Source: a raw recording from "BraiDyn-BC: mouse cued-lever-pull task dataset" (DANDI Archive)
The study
25 mice were trained over 15 sessions to pull a lever after a tone for water, while activity across the dorsal cortex was imaged along with behaviour. The collection was made to relate cortex-wide activity to movement and to behavioural change during learning; the same mice were also imaged at rest.

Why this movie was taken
It is one resting-state recording of many, not chosen for what it shows. Awake, head-fixed, satiated male VG1-GC#85 (VGluT1-Cre::Ai162, 92 days) after training day 1; no tones or rewards, lever free. GCaMP6s in excitatory neurons, seen through the intact skull, reports population calcium, not single cells. Olfactory bulbs top, visual cortex bottom, left hemisphere left. Left panel: blue-excited fluorescence, fixed contrast. Right: blue minus violet dF/F against each pixel's 25th percentile in this clip, black -9.3%, white +28.7%; some blood-flow signal may remain on vessels. A 0-59.4 s excerpt, 199 frames about 0.3 s apart, each averaging 9 raw frames, so faster events are blurred. Scale not recorded. Sensors: lever pulled 44.4, 56.2 s; lick-sensor contacts 3.1-9.6, 12.3-23.6 s; body movement highest at 24-26 s, also raised at 2-4 and 44-46 s.

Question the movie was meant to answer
How does activity across the dorsal cortex vary in space and time at rest, and does it relate to the recorded movements?

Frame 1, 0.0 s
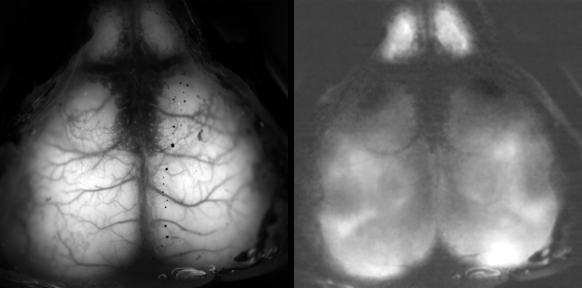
The dorsal cortex of this awake mouse is a sheet of linked areas: frontal motor cortex behind the olfactory bulbs, somatosensory cortex further back and to the side, retrosplenial cortex along the midline, and visual cortex at the rear. Its excitatory neurons excite one another locally and over long distances, including across the corpus callosum, while thalamic input and neuromodulators set their overall drive. When they spike, calcium enters and GCaMP6s brightens, so each pixel sums many cell bodies, dendrites and axons, smoothed by the sensor's slow decay. With no tones or rewards, the recording asks how activity varies spontaneously and whether it follows licking, body movement or lever pulls.

At the outset, activity is already raised over nearly the whole cortex, but unevenly. Both olfactory bulbs are well above their low reference level (about 24%), possibly driven by sniffing, which was not measured. Posterior visual cortex is just as high, most strongly on the right, and patches further forward, probably somatosensory, are raised in both hemispheres. Medial frontal and retrosplenial cortex are only modestly active (about 9–13%), and anterolateral frontal cortex alone sits at its reference, with a small low spot on each side. This rough mirror symmetry suggests shared or callosal drive. Because no lick contact is recorded until 3.1 s, the pattern need not reflect licking, though one frame cannot show whether it is rising or fading.

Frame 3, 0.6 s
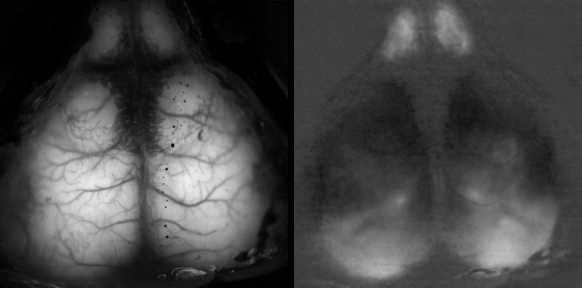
The cortex is coming down from a bout of excitatory activity, which settles the question left open at the start: the opening pattern was fading. GCaMP6s signal falls across both hemispheres and the olfactory bulbs within 0.6 s. This is quick for so slow a sensor, so excitatory firing has probably dropped sharply across many areas, although imperfectly corrected blood flow could add to the fall.

The decline is ordered. The small low spots in anterolateral frontal cortex widen by 0.3 s, and by 0.6 s most frontal and much lateral somatosensory cortex lies below its own reference. Visual cortex dims but stays high. A small focus in each hemisphere, probably hindlimb or trunk somatosensory cortex where it borders parietal cortex, now stands out at about 8–9% because it faded less than its surroundings. The matched timing on the two sides suggests withdrawal of a shared drive, perhaps thalamic or neuromodulatory, with local circuits sustaining the posterior areas longer. No licking or lever pull is recorded here.

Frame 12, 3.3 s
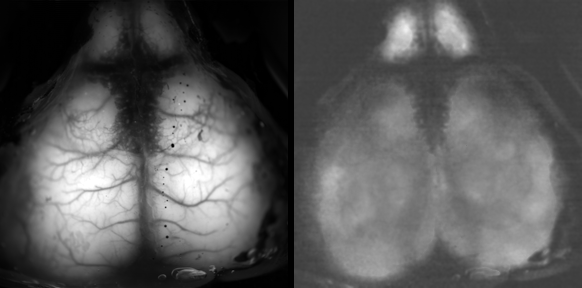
The cortex passes through a deep, brief trough and then switches into a broadly active state as the animal starts to move. By 1.2 s GCaMP6s signal in frontal and lateral somatosensory cortex has dropped to or below the display floor on both sides, while visual cortex stays raised. The trough follows cortical territories rather than vessels, which favours a synchronous pause in excitatory firing, probably from lost thalamic or recurrent drive, though correction error could deepen it.

Recovery is fast and ordered. Medial frontal cortex returns first, by 1.8 s, and lateral somatosensory cortex is still low at 2.4 s. By 3.0 s the whole dorsal cortex is raised, with medial frontal, probably secondary motor, and lateral somatosensory cortex strongest.

Body movement is raised from 2 s and the first lick contact comes at 3.1 s, so the rise largely precedes contact. Arousal, movement preparation and movement feedback could all contribute. The bulbs brighten too, perhaps with sniffing.

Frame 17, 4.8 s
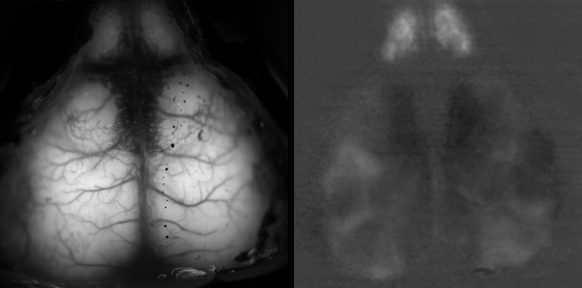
The broad activation narrows onto sensory territories and then collapses, although lick contacts continue throughout. By 3.6 s excitatory activity strengthens in lateral somatosensory cortex of both hemispheres, and by 3.9 s it breaks into patches around a dimmer core, probably barrel cortex. The brightest patch lies in front of and medial to that core, probably in limb or orofacial somatosensory cortex, so touch and movement feedback are plausible drives. Meanwhile anterolateral frontal cortex dips, most clearly on the right by 4.2 s.

GCaMP6s signal then falls steeply between 4.2 and 4.8 s. Medial frontal cortex, which led the rise, ends below its reference, while weak activity persists around the left somatosensory core and in posterior cortex. The bulbs stay high until 4.5 s, then drop. Because the fall follows the raised body movement at 2–4 s rather than the end of licking, licking alone does not sustain the active state; waning arousal or recurrent drive probably ends it, though blood-flow error may exaggerate the depth.

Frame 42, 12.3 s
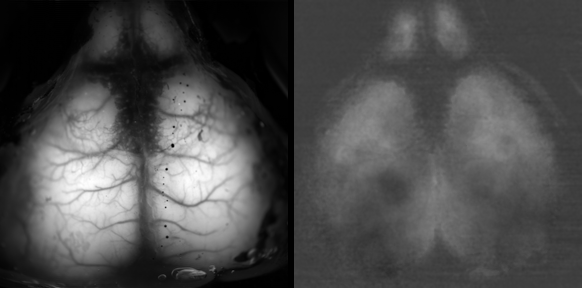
The cortex completes its collapse in a brief, nearly cortex-wide pause, then excitatory activity shifts between frontal and posterior networks. At 5.4 s about 70% of the sheet lies more than 4% below reference, and the uncorrected fluorescence falls as far, so synchronous loss of firing is likelier than blood-flow error. Lick contacts continue, so licking does not prevent it. By 6.0 s the frontal poles recover on both sides while right lateral somatosensory cortex stays low, so the hemispheres are only partly coupled, and at 6.6 s retrosplenial cortex is the most active area. Frontal cortex and adjoining somatosensory cortex strengthen together by 8.4 s. At 9.9 s medial frontal cortex is quiet while lateral somatosensory patches, visual and retrosplenial cortex are raised.

At 11.1 s this reverses in a flash: anterolateral frontal cortex jumps from about 4% to 25%, its highest level so far, with a lateral band beside it, then halves by 11.4 s, while parietal and visual cortex lie below reference. The symmetry suggests callosal or shared thalamic drive. Other work describes brief, bilateral frontal–lateral flashes as epileptiform in some GCaMP6 lines (PMC5604087); these averaged frames cannot tell a normal burst from such an event.

The flash falls between lick contacts, so contact cannot be its immediate trigger, and the bulbs are dim, arguing against one global drive. Most of the sheet is below reference at 11.7 s, before frontal and retrosplenial cortex rise again by 12.3 s, as contacts resume.

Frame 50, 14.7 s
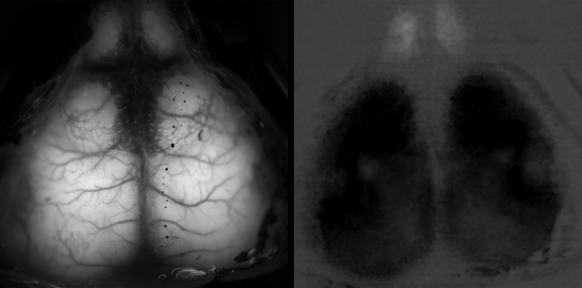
The cortex repeats the sequence seen around 3–5 s: broad activation, narrowing onto somatosensory cortex, then collapse. By 12.6 s excitatory activity covers the whole sheet, and at 12.9 s the somatosensory patches peak in both hemispheres together with parietal and visual cortex. By 13.2 s anterolateral frontal cortex is below its reference and the fading somatosensory patches stand out, with visual cortex still raised. Body movement is not flagged as raised here, so the earlier link between collapse and the end of movement weakens; a recurring network cycle, possibly locked to licking bouts, now seems at least as likely.

The shutdown is staggered. Medial frontal, somatosensory and posterior activity falls by 13.8 s as an anterolateral frontal band briefly recovers. Medial frontal cortex sinks further by 14.1 s, and the anterolateral band holds near reference until 14.4 s, then plunges, so that by 14.7 s about 94% of the sheet is more than 4% below reference and most frontal cortex is at the display floor. The uncorrected fluorescence dims almost as much, so the drop is not just a correction error, though blood flow may add to it. Small somatosensory foci resist, and the bulbs dim but stay raised. Lost thalamic or recurrent drive probably silences cortex, while the bulbs keep separate, perhaps sniff-driven, input.

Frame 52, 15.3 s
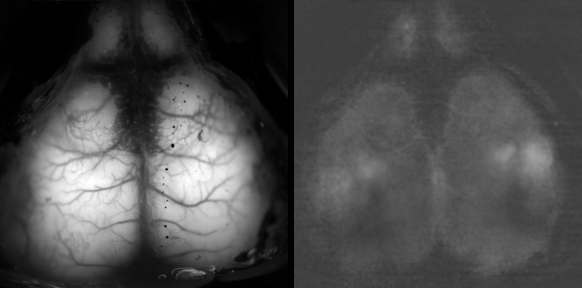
The cortex leaves its shutdown within 0.6 s, and excitatory activity returns from the front, as it did near 2–3 s, but by a different route: the anterolateral frontal poles lead this time, and somatosensory cortex, last to recover then, dominates now. By 15.0 s the frontal poles are back near reference on both sides, while a band through more posterior motor and lateral somatosensory cortex, and much of left posterior cortex, is still low. By 15.3 s almost the whole cortical sheet is modestly raised, and paired somatosensory patches dominate, more strongly on the right.

These patches grow from the foci that resisted the shutdown, so those circuits probably kept some thalamic or recurrent drive and were first to amplify its return. Orofacial or limb feedback during the licking period is plausible, but body movement is not flagged here. The probable barrel core behind them stays dimmer.

The bulbs, which were already fading before the shutdown, stay low and flat while cortex rebounds, again arguing against one global drive. So brief a silence and rebound resembles the synchronous pauses described in other work during quiet wakefulness, although this mouse is intermittently licking.

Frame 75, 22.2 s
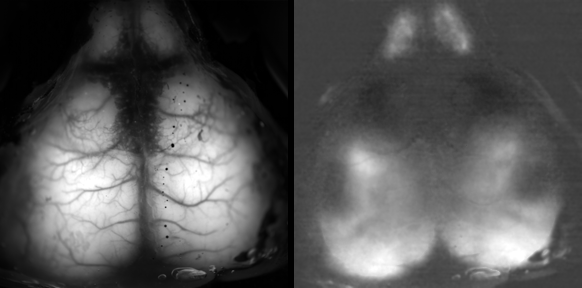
The cortex shifts from a frontal and somatosensory state to a posterior one, the reverse of the switch seen near 11 s, with a brief whole-sheet burst at the turn. At 16.5–18.0 s medial frontal and lateral somatosensory cortex are mostly raised while parietal and visual cortex are low. By 18.6 s activity appears in retrosplenial and medial visual cortex. At 19.8 s anterolateral frontal cortex and the medial somatosensory patches, probably limb areas, are raised, but lateral somatosensory cortex has fallen below reference on both sides. At 20.4 s excitatory activity jumps across nearly the whole cortex, strongest in anterolateral frontal and left lateral somatosensory cortex, and the frontal part halves within 0.3 s. Visual cortex then climbs back to its opening level by 22.2 s, with the medial patches, while anterolateral frontal cortex drops.

Lick contacts continue throughout, so licking alone cannot set this pattern. The burst and the visual rise also precede the strongest body movement, at 24–26 s; building arousal, visual input or spontaneous thalamocortical drive could explain them.

The bulbs are dim at the frontal peaks and bright with visual cortex, as at 0 s. Sniffing and posterior activation may share a behavioural state, although this remains a guess.

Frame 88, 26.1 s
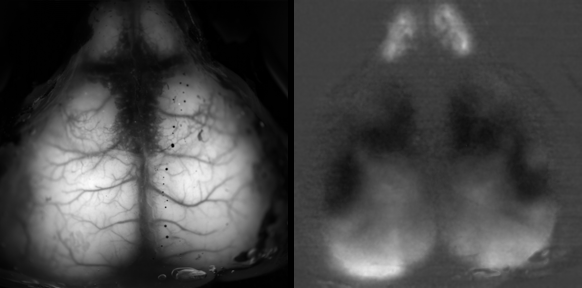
The strongest body movement brings a brief whole-cortex activation, and only part of it outlasts the onset. First, between 22.2 and 23.4 s, excitatory activity drops in frontal and somatosensory cortex on both sides while visual cortex stays high, so posterior circuits probably have separate drive. From 23.7 to 24.6 s, as movement rises and licking ends, nearly the whole dorsal cortex is raised, anterolateral frontal cortex least. As at 2–4 s, a trough gives way to broad activation around movement, but this one is stronger and longer than the 20.4 s burst, which came without raised movement.

The new activity peaks at 24.3 s in paired medial patches, probably trunk and hindlimb somatosensory cortex extending toward parietal cortex, consistent with feedback from body movement. By 24.9 s frontal cortex is below reference although movement is still flagged, so movement does not sustain activity everywhere. A small focus appears only in right lateral somatosensory cortex, brightest at 24.6 s and flickering until 25.8 s, perhaps from one-sided whisker or face input.

By 26.1 s the medial patches fade and frontal and lateral cortex sink, leaving visual cortex, now stronger on the left, and the bulbs raised.

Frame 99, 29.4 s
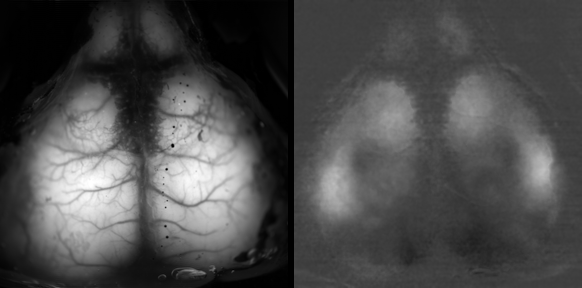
The cortex goes through another trough and rebound, then settles into a frontal–lateral somatosensory state. By 26.7 s corrected excitatory activity in frontal and lateral somatosensory cortex is at or near the display floor, deepest laterally on the left, while the medial patches and posterior visual cortex keep weak activity. Here the uncorrected fluorescence is only about 1–2% below reference, so most of the depth comes from the blood-flow correction after the movement, and firing may have fallen far less than in the 14.7 s shutdown. The bulbs fall together with visual cortex, supporting their suggested shared state.

By 27.3 s most of the sheet is modestly raised, frontal cortex most, and the uncorrected signal jumps too, so this rebound is real. No licking or raised movement is recorded here, so neither is needed for a rebound; recurrent or thalamic drive can probably restart cortex alone.

The rebound fades by 27.6 s. Paired medial frontal foci and lateral somatosensory patches then strengthen together from 28.2 s, and the lateral patches dominate both hemispheres by 29.1–29.4 s, as visual cortex falls. In other work, whisker motor and sensory cortex are reciprocally connected, so unmeasured whisking or spontaneous exchange between them is possible.

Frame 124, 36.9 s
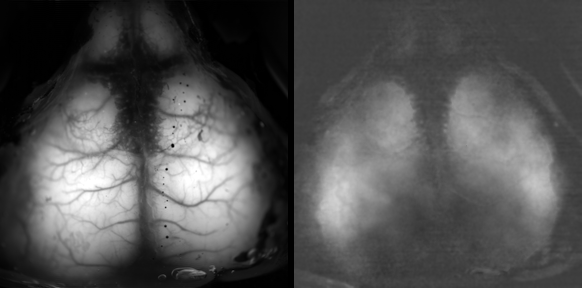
The cortex keeps returning to the same frontal–lateral somatosensory state with no licking, lever pull or raised movement recorded, so this looks like a preferred resting configuration, although unmeasured whisking could drive it. First, at 30.0 s, nearly the whole sheet is briefly raised, with right visual cortex strongest, so a whole-cortex activation needs no recorded movement. By 30.6 s frontal and somatosensory activity has nearly gone and visual cortex is left, strongly on the right but only in a small lateral focus on the left. Such asymmetry argues against a purely shared drive; one-sided visual input or local thalamocortical activity could explain it.

From 31.2 s medial frontal and lateral somatosensory cortex are active again on both sides, while the medial somatosensory areas, probably limb cortex, are at first below reference. The pattern flickers but persists at 31.8, 33.0 and 34.5 s, with weak paired retrosplenial foci joining. At 35.7 s activity is flatter and reaches posterior cortex, then by 36.9 s a broad frontal-to-somatosensory band strengthens as visual and retrosplenial cortex fall.

The bulbs rise only weakly with visual cortex at 30.3 s (about 5%) and are at or below reference during the posterior rise at 35.7 s, so their suggested shared state is not consistent.

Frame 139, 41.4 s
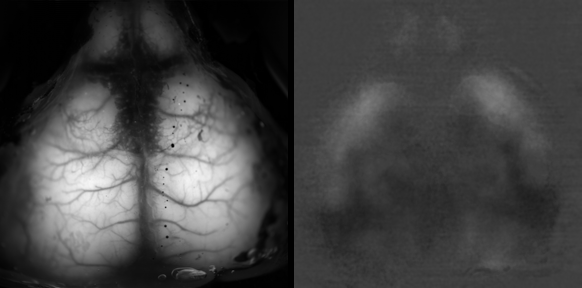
The frontal–lateral somatosensory state reaches its strongest expression, fades, and gives way to a different frontal territory. By 37.8 s excitatory activity concentrates in medial frontal foci and lateral somatosensory cortex, probably including whisker areas, on both sides. Activity spreads across the sheet at 38.4 s, again with no recorded movement, then narrows by 39.0 s to the same paired nodes, with the right somatosensory one stronger and broader. In other work these areas are reciprocally connected, so mutual excitation may help sustain them, but silencing the motor-to-sensory axons left whisking-related barrel activity intact while thalamic and secondary somatosensory input mattered (PMC10860602); shared thalamic drive or unmeasured whisking is at least as plausible.

The nodes fade between 39.0 and 40.5 s, when the sheet is almost flat. A symmetric anterolateral frontal band then appears at 40.8 s and pulses until 41.4 s as posterior lateral cortex drops below reference. Frontal cortex is therefore not one unit, as my frontal–posterior description implied. In other work anterolateral motor cortex helps plan licking (PMC10620095), but no contact is recorded here, and the lever pull is 3 s away, so a preparatory role is only a guess.

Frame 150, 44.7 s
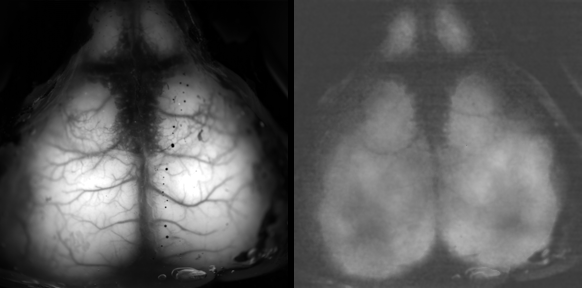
The cortex moves from another trough into whole-sheet activation around the lever pull at 44.4 s. The anterolateral frontal band is gone by 42.0 s, which weakens my guess that it prepared the pull. Visual cortex and small lateral somatosensory foci are briefly active then, but by 42.6 s visual activity has faded and an oblique motor–somatosensory band reaches its low point on both sides.

Excitatory activity rebuilds from 43.2 s in medial frontal and lateral somatosensory cortex, strengthening to 44.1 s, before the pull. This could be movement preparation or early unrecorded movement, but the same paired state arose earlier without a pull, so it does not predict one.

Between 44.1 and 44.7 s, activity spreads to limb somatosensory, parietal, retrosplenial and visual cortex, while anterolateral frontal cortex falls. It is somewhat stronger on the right, although this lever is trained with the right forelimb, whose feedback should favour the left hemisphere; arousal or whole-body movement therefore fits better than forelimb feedback alone. The bulbs jump up only now, with sniffing a possible drive. Movement accompanies this broad activation, as at 3 and 24 s, but equally widespread ones at 20.4, 30.0 and 38.4 s came without it.

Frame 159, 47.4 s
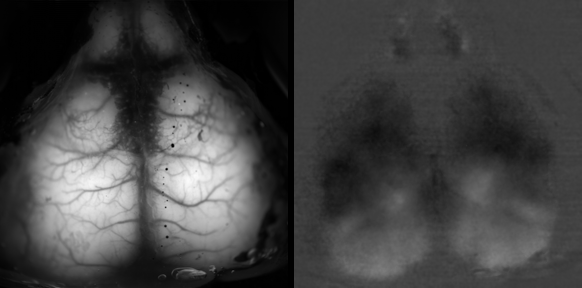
The whole-sheet activation around the pull splits into opposing territories. Between 45.0 and 45.6 s excitatory activity builds in paired medial patches, probably limb and trunk somatosensory cortex, and visual cortex reaches the display ceiling, while frontal cortex sinks. By 46.2 s anterolateral frontal cortex and a sharply bounded lateral somatosensory patch are below reference on both sides. That patch is the same territory as the earlier lateral nodes, so probably whisker cortex. As at 24–26 s, movement feedback could drive the medial patches and arousal the visual areas; withdrawn thalamic drive or local inhibition could quiet the rest, though inhibitory cells are unlabelled. The uncorrected fluorescence falls even further in these low areas, so the correction has not created them.

Posterior activity outlasts the raised movement, and frontal cortex returns to reference at 46.8 s, and slightly above it at 47.1 s, while visual cortex stays raised, so the opposition is not obligatory. By 47.4 s posterior activity and the bulbs have fallen steeply, in the uncorrected signal too. Frontal and lateral cortex read low again, but there the uncorrected signal is near reference, so that part may be blood flow. The bulbs again rise and fall with visual cortex, perhaps through shared arousal and sniffing.

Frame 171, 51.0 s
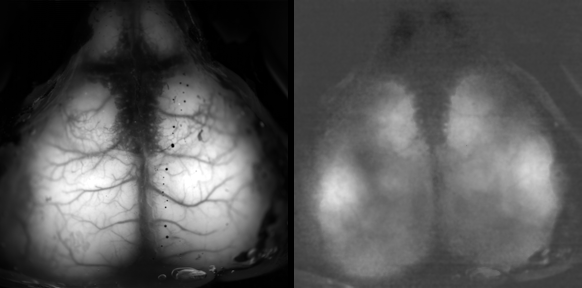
The cortex passes through one of its most extensive shutdowns of the recording, then rebuilds its frontal–lateral somatosensory state. At 48.0 s excitatory activity in motor and somatosensory cortex is at or near the display floor on both sides, less so at the frontal poles, visual cortex has lost nearly all its excess, and the bulbs are below reference. The uncorrected fluorescence falls almost as far, so the pause is probably real. By 48.6 s medial frontal, lateral somatosensory and posterior visual areas are active again, so synchronous firing probably resumes abruptly, driven by thalamus or recurrent excitation. The bulbs stay low, showing that cortex restarts without them.

The rebound does not hold one pattern. Frontal and retrosplenial activity broadens at 49.2 s, then by 49.8 s an anterolateral frontal arc remains while posterior lateral cortex dips. A compact focus in left medial somatosensory cortex, probably a limb area, has no equal partner on the right; one-sided limb input or local recurrence could explain it. By 50.4 s visual cortex is below reference as the paired nodes rise, yet at 51.0 s both strengthen together and nearly the whole sheet is raised, so they are not obligatory opponents. No licking, pull or raised movement is recorded here.

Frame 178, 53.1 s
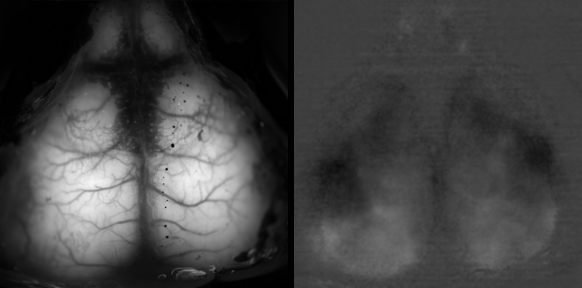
The frontal–lateral somatosensory state breaks up in two steps, with one rebound between them. By 51.6 s excitatory activity in anterolateral frontal cortex has dropped below reference and the lateral somatosensory nodes have faded by more than half, while medial frontal cortex holds on better. By 52.2 s nearly the whole sheet is raised again and both paired nodes return, so the circuits were probably still excitable and recurrent or thalamic drive could re-engage them.

The second collapse is staggered. Anterolateral frontal cortex falls first, by 52.5 s. Medial frontal and lateral somatosensory cortex then fall in step, halving by 52.5 s and reaching reference or below by 53.1 s, with the lateral low starting on the left at 52.8 s and ending deepest. That the two paired nodes switch off together, as they switch on, suggests a shared drive being withdrawn. The anterolateral edge is already recovering by 53.1 s while the lateral nodes sink, so areas lose and regain drive at different times rather than as one block. Visual cortex stays weakly raised.

The bulbs brighten from 52.2 to 52.8 s and then fade, perhaps with a sniffing bout. No licking, pull or raised movement is recorded.

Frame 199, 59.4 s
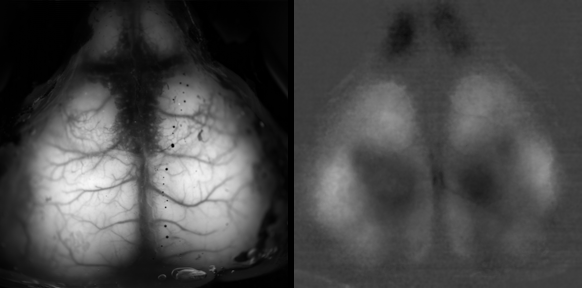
The cortex repeats a weaker whole-sheet activation around a second lever pull, at 56.2 s, then returns to its frontal–lateral somatosensory state. The lateral trough ends unevenly: by 54.0 s a compact right lateral somatosensory focus is strongly active with only a weak left partner, perhaps from one-sided face or whisker input. By 55.2 s excitatory activity has spread to limb somatosensory, parietal and retrosplenial cortex, more on the right, before the pull, so preparation or early movement could contribute.

At 56.4 s the medial limb–trunk patches and visual cortex dominate while lateral somatosensory cortex lags, as after the first pull. Body movement is not flagged as raised, so limb feedback or arousal may suffice. The bulbs go from deeply low to slightly raised, again perhaps with sniffing.

Visual cortex does not outlast this activation: an anterolateral frontal–somatosensory band takes over by 57.3 s, and by 57.9 s the paired medial frontal and lateral nodes are active while visual cortex is below reference. A brief trough in lateral motor and somatosensory cortex at 58.8 s ends in a sharp frontal and lateral rebound at 59.1 s. At 59.4 s the nodes remain raised while the medial patches and bulbs are low: nearly the reverse of the pull pattern. Movement thus seems to bias an ongoing cycle that also runs without it.

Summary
Excitatory neurons of the dorsal cortex are linked by local, long-range and callosal connections, and probably share thalamic and neuromodulatory drive. GCaMP6s shows their population activity switching among a few largely mirror-symmetric states within about a second. Activity fell from a broad, posterior-weighted state at 0 s into a trough at 1.2 s, then spread across the cortex by 3.0 s, during raised movement. During licking it alternated between frontal–lateral (11.1 s) and posterior (22.2 s) patterns. Shutdowns of most of the sheet at 5.4, 14.7 and 48.0 s rebounded, at least in frontal cortex, within about 0.6 s. Broad activation accompanied the strongest movement (24.0 s) and both lever pulls (44.7, 55–56 s). After the first two, frontal and lateral somatosensory cortex fell below reference while visual cortex outlasted them; after the second pull visual cortex fell and frontal cortex rose. Between these events, and again at 59.4 s, cortex returned to paired medial frontal and lateral somatosensory nodes, which rose and fell together (correlation 0.90). Recurrent and thalamic circuits probably generate this cycle, and movement biases it.

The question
The movie answers this partly. The spatial and temporal variation is clear: frontal and retrosplenial cortex are raised at 12.3 s, mainly visual cortex at 26.1 s, nearly the whole sheet at 44.7 s, and the paired frontal–lateral nodes at 59.4 s. The relation to movement depends on the area. Across 2 s averages, the medial limb–trunk patches follow body movement closely (correlation 0.84, or 0.72 without the strongest bout), as do retrosplenial and visual cortex (0.72, 0.70), while the medial frontal and lateral nodes do not (about −0.1) and anterolateral frontal cortex tends to fall (−0.4). The same mouse's task recording shows the same arrangement. Whole-sheet extent is not a movement signature: equally wide activations came without flagged movement (20.4, 30.0, 38.4, 51.0 s), and activity rose before both pulls. No single pattern tracked licking. With two pulls, unmeasured whisking and sniffing, and a slow sensor, cause and direction cannot be settled.

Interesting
1. The olfactory bulbs often follow visual cortex (0, 26.1, 47.4 s; correlation 0.57) but separate from it at 35.7 s, and stay low through the 48.6 s rebound. Sniffing and posterior activation may share an arousal state. Confidence is low to moderate. Record respiration and pupil, and repeat with nasal airflow blocked.

2. Medial limb–trunk patches and lateral somatosensory cortex, probably whisker areas, trade places: the first dominate after the pulls (45.6, 56.4 s), the second at 59.4 s. Body and whisker circuits may compete, or limb and whisker movements may simply alternate. The pattern is fairly certain, the mechanism is not. Track limbs and whiskers on video, then silence one area optogenetically.

3. Brief shutdowns with rapid rebound (5.4, 14.7, 48.0 s) and sharp frontal–lateral flashes (11.1, 18.0, 20.4 s) may be the synchronous pauses and bursts of quiet wakefulness, or abnormal synchrony: other work reports large, brief, bilateral flashes in some GCaMP6 lines, mostly in frontal and somatosensory cortex, though rarely with a VGluT1 driver, and did not test this one (PMC5604087). Both features recur in this mouse's task recording and in one other resting mouse of the line, but not in a second. These drops also appear in uncorrected fluorescence, whereas the 26.7 s trough is mostly blood-flow correction; their nature is uncertain. Record cortical and thalamic spiking with field potentials at full speed, and compare other indicator lines.

